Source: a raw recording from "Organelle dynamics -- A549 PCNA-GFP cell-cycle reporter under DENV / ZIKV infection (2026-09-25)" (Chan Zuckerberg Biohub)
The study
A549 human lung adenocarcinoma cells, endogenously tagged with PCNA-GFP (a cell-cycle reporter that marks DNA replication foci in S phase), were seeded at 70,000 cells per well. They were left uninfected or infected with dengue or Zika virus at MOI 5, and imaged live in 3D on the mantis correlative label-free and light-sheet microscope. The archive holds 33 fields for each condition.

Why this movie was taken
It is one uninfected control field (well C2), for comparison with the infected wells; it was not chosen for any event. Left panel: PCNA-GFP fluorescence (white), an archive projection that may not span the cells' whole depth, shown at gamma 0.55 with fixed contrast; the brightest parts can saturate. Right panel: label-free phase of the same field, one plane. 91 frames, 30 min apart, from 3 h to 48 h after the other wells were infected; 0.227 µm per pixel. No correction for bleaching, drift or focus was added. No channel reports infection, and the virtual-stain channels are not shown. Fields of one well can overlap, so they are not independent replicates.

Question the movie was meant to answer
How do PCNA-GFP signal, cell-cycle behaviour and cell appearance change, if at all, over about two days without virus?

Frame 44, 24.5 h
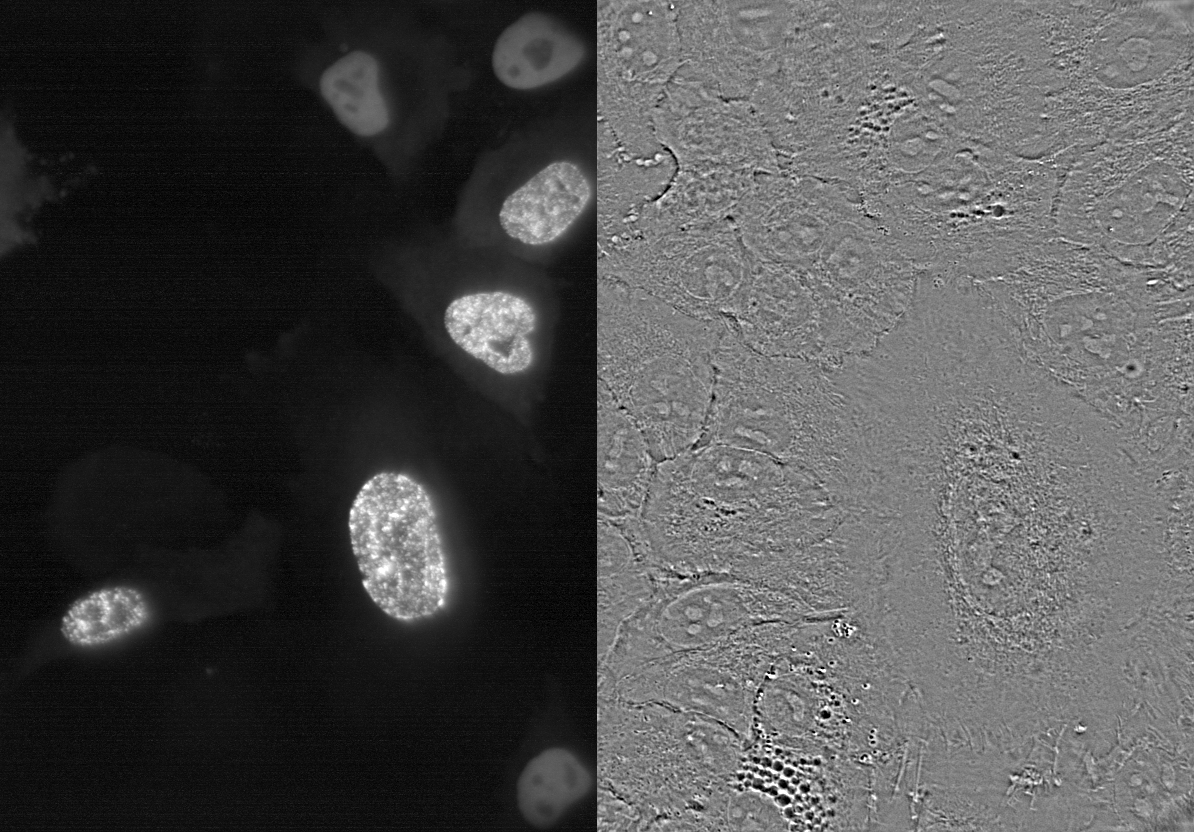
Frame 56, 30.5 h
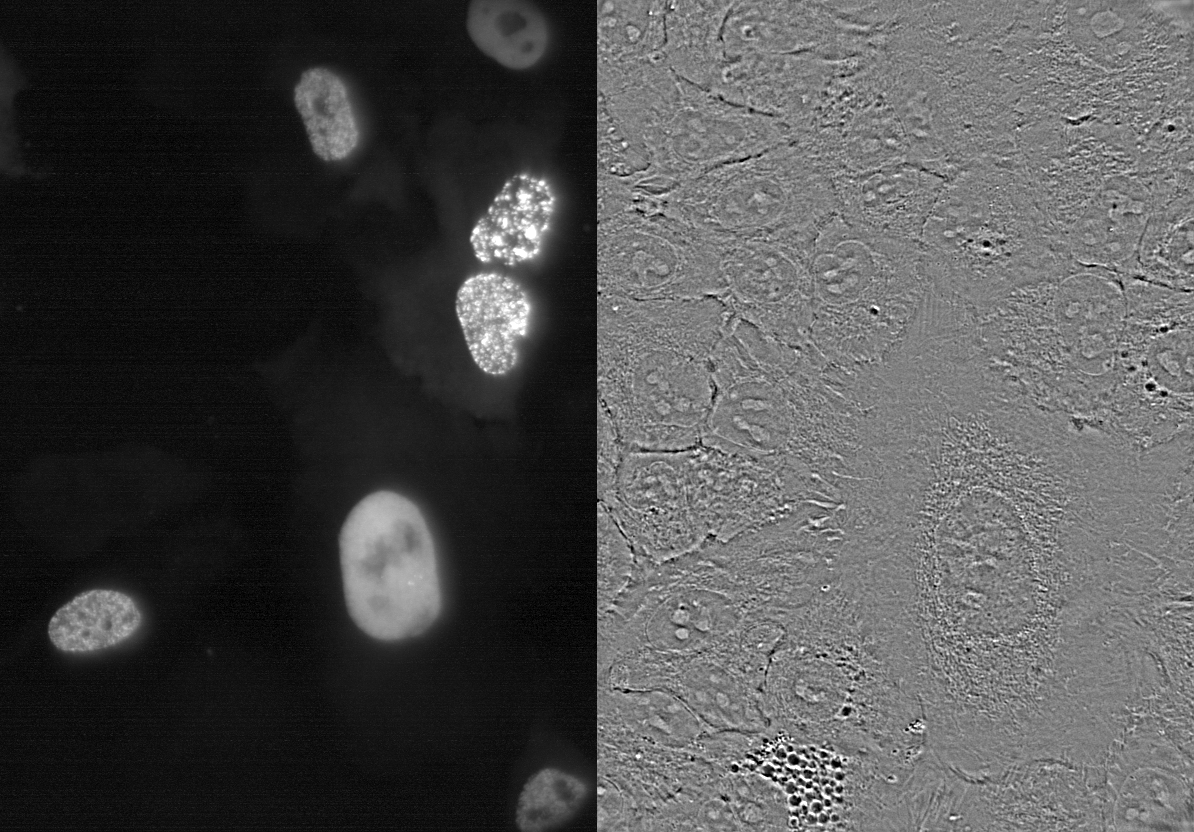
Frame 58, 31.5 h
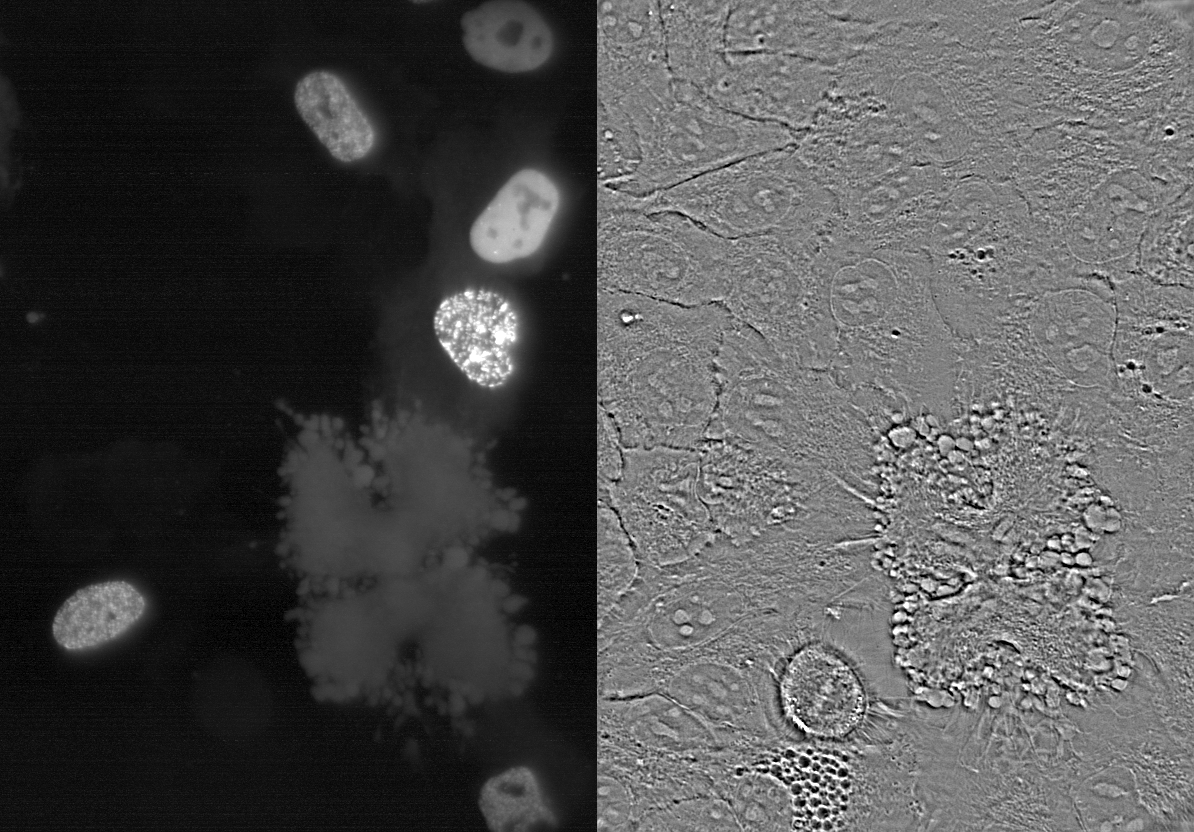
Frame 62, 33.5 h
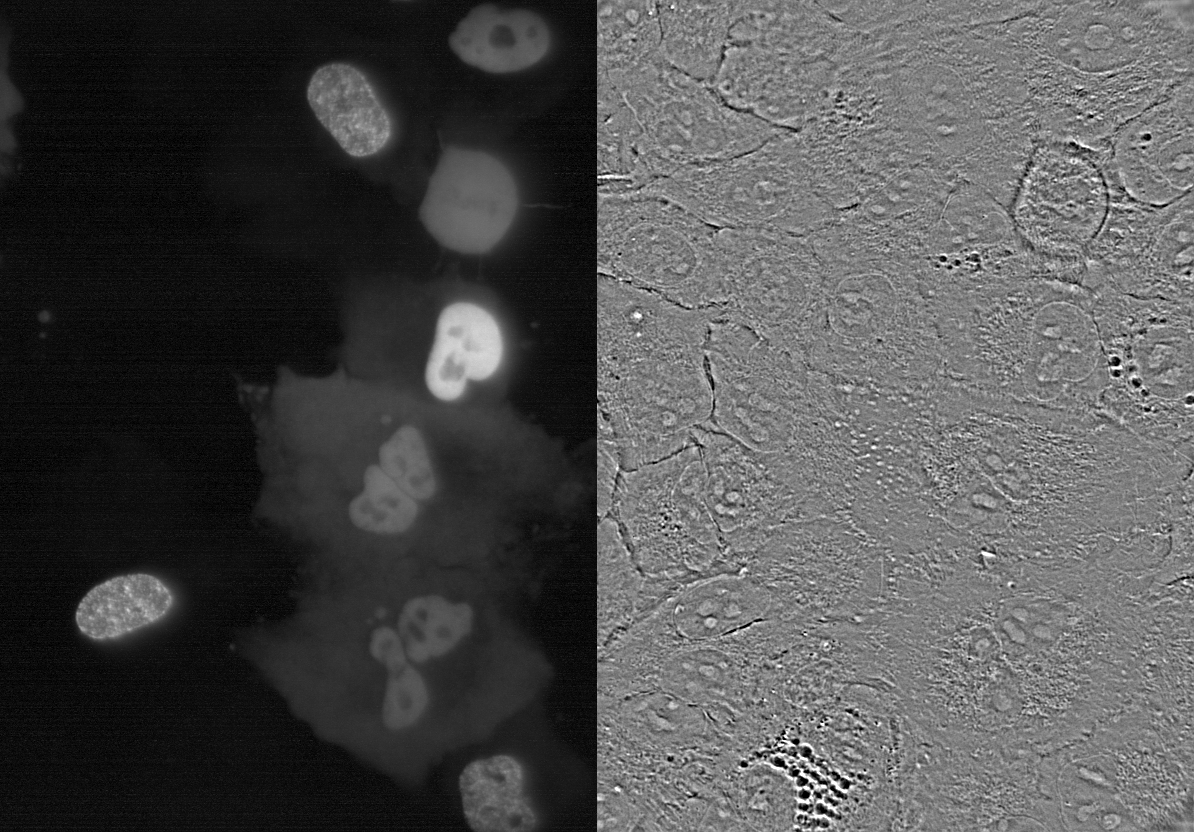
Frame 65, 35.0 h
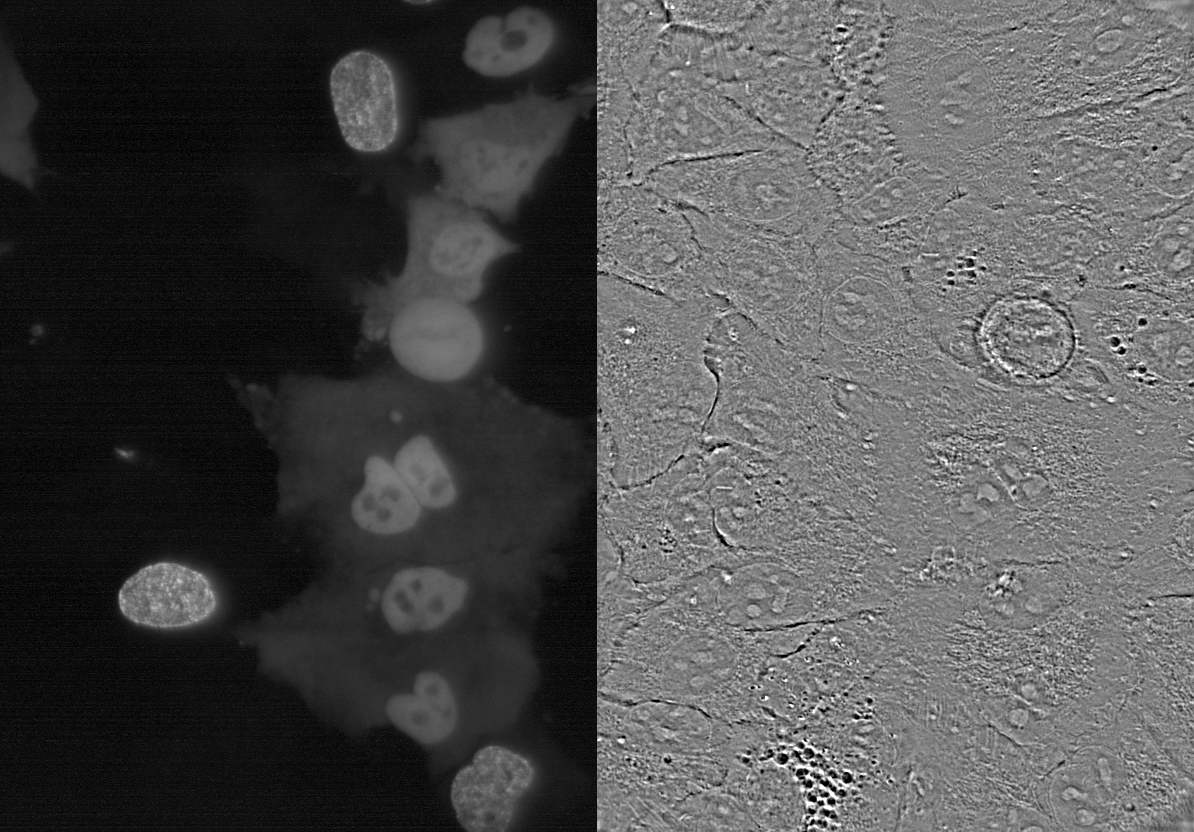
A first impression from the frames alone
A four-way cleavage collapses pairwise into two multinucleate cells. Seen: the rounded cell has PCNA-poor bars meeting at angles at 31.0 h, four blebbing lobes at 31.5 h, and by 32.5 h two flat cells with two main nuclear groups each. Inference: a multipolar spindle set up several furrows and only one division plane held, perhaps because furrows between poles without a robust midzone regress. Multipolar division is known in polyploid cancer cells. The orderly pairwise outcome is the unusual part, because a one-cell tetrapolar mitosis became an almost bipolar partition of four nuclei. In an uninfected control it also warns that multinucleate cells in the virus wells need not be virus-induced syncytia.

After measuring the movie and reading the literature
Giant cell splits four ways, ends as two
In one film, one uninfected giant lung-cancer cell began splitting into four parts but appears to have ended as two cells with several nuclei each, one of which later collapsed as a single unit; a similar outcome has been filmed before in another lung cancer line.

The tests that would settle this (3D stack, membrane, tubulin and centrosome labels) could not be run. What follows rests on one cell in one movie.

A giant uninfected A549 cell with a single nucleus, about twice the area of neighbouring late-S nuclei (557-585 against 269-310 µm²), completed S phase and G2 and rounded at 31.0 h. PCNA-poor bars, read as condensed chromosomes, form a branched figure and not one plate. Half an hour later the cell is a blebbing body with four lobes and four main indentations, roughly 18-25 µm deep (mask approximate). At 32.0 h each lobe has a nucleus. Single-plane phase agrees with the fluorescence projection, so the four-way start is not a projection effect.

By 32.5-33.5 h both cross-clefts are gone, while the horizontal boundary persists as a dark cleft and a row of bleb remnants. The pairwise outcome is therefore there to see, with one refinement: one lower nucleus is bilobed and soon looks like two joined bodies.

Does merger mean shared cytoplasm? A vanished boundary is weak evidence, and projection can hide a thin membrane. In field_C_2_0092 one ordinary sister pair also looks binucleate within an hour, then starts S phase at different times. The lower pair has better evidence: at 40.5-43 h its nuclei flank one organelle mass, and at 43.5 h the whole lower half contracts as one blebbing body while the upper half stays spread. Against this, nuclear PCNA in the two lower nuclei drifts apart, 0.236 against 0.191 by 39.5 h, which one cytoplasm permits but does not predict. The upper pair has one outline but no independent test, and a bright line between its nuclei may be touching envelopes or a membrane.

The separation of upper from lower is well supported, because one half collapsed alone. Four poles, polyploidy and a weak midzone as the cause are inferences. The collapse about 12 h after division looks like death, by morphology only.

No second case appeared in 0 of 5 other movies, scanned every third frame. The only look-alike was two neighbouring cells dividing together.

The result is not new in kind. In chrysotile-treated lung carcinoma cells, an anaphase giving four daughters that merged into two has been filmed (PMC3071733, Fig. 6E caption). Spontaneous tripolar mitosis with cytokinesis failure is also documented (PMC13325660). This movie adds one untreated A549 example with its S-phase history and 16 h of follow-up. A practical caution follows: multinucleate-looking cells in infected wells need lineage evidence before being called syncytia.

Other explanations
1. Separate daughters that abut or overlap: about 25% for the upper pair, about 15% for the lower. For: ordinary sisters look merged at this contrast; bright line between the upper nuclei in phase, either touching envelopes or a membrane; lower-pair PCNA divergence. Against: lower nuclei share one organelle mass and one collapse, although two tightly apposed cells dying together is not formally excluded; upper pair has one outline and one granular zone at frames 60-62.
2. Ordinary bipolar division with blebbing and lobed nuclei: about 4%. For: two cells at the end, and ordinary daughters here can have lobed nuclei. Against: branched plate, four deep indentations, four well-spaced nuclei at frame 59.
3. Two cells dividing side by side: about 1%. It occurs in field_C_2_0133, but here there was one nucleus and one rounded body.
4. Focus, splice or projection artefact producing the four lobes: about 1%. Single-plane phase shows the same lobes as the projection. Projection can, however, hide a thin vertical or sloping membrane, which is rival 1.

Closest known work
NEAREST: PMC3071733 (passages opened). HK2 non-small-cell lung carcinoma cells, tubulin-GFP, chrysotile-treated: the Fig. 6E caption says a cell entered anaphase generating four daughter cells, but they merged in telophase and formed only two. Same: live four-to-two merger in lung cancer. Differs: asbestos treatment, tubulin label, 2-3 h observation; all filmed control divisions were bipolar, though 2.37% of control divisions were multipolar in fixed cells. Figure not viewed. What is left as new: one untreated A549 example with its preceding S phase and 16 h of follow-up.
- PMC13325660 (passages opened): spontaneous, drug-free tripolar mitosis with cytokinesis failure giving polyploid progeny. Differs: tripolar.
- PMC2289843 (passages opened): tetrapolar metaphase ending in three daughter nuclei; near-random segregation in cell lines.
- PMC6721694 (passages opened): multipolar division of polyploid cells; cites 97% of binuclear HeLa cells forming tri- or tetrapolar spindles with three or four daughters.
- PMC6199859 (passages opened): A549 giant cells after staurosporine; polynucleated giant cells not seen in untreated cultures.
- PMC4891019 (abstract only): cytokinesis regression as a cause of multinucleation.
- PMC7349700, PMC9016623 (abstracts only): Dictyostelium multinucleate cells with unilateral furrows between asters.

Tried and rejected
- Boundary loss as proof of fusion: rejected, because an ordinary sister pair that later behaves as two cells also loses it.
- Equal nuclear PCNA within pairs at frame 59 as proof of shared cytoplasm: rejected; ordinary sisters would be expected to match, and the lower pair diverges later. The automatic splitting in a check is unreliable after frame 60 (touching nuclei) and its script stopped at frame 78; its later values, for example 0.186 v 0.231 at frame 74, are in the same direction as a check.
- S-phase synchrony: not available; no daughter nucleus shows foci by 48 h or by collapse.
- Vertical intensity profiles: output cut off and confounded by nuclei; not used.
- Counting poles from the frame 57 bars: not reliable at this contrast.
- Rate of multipolar division: not estimated.

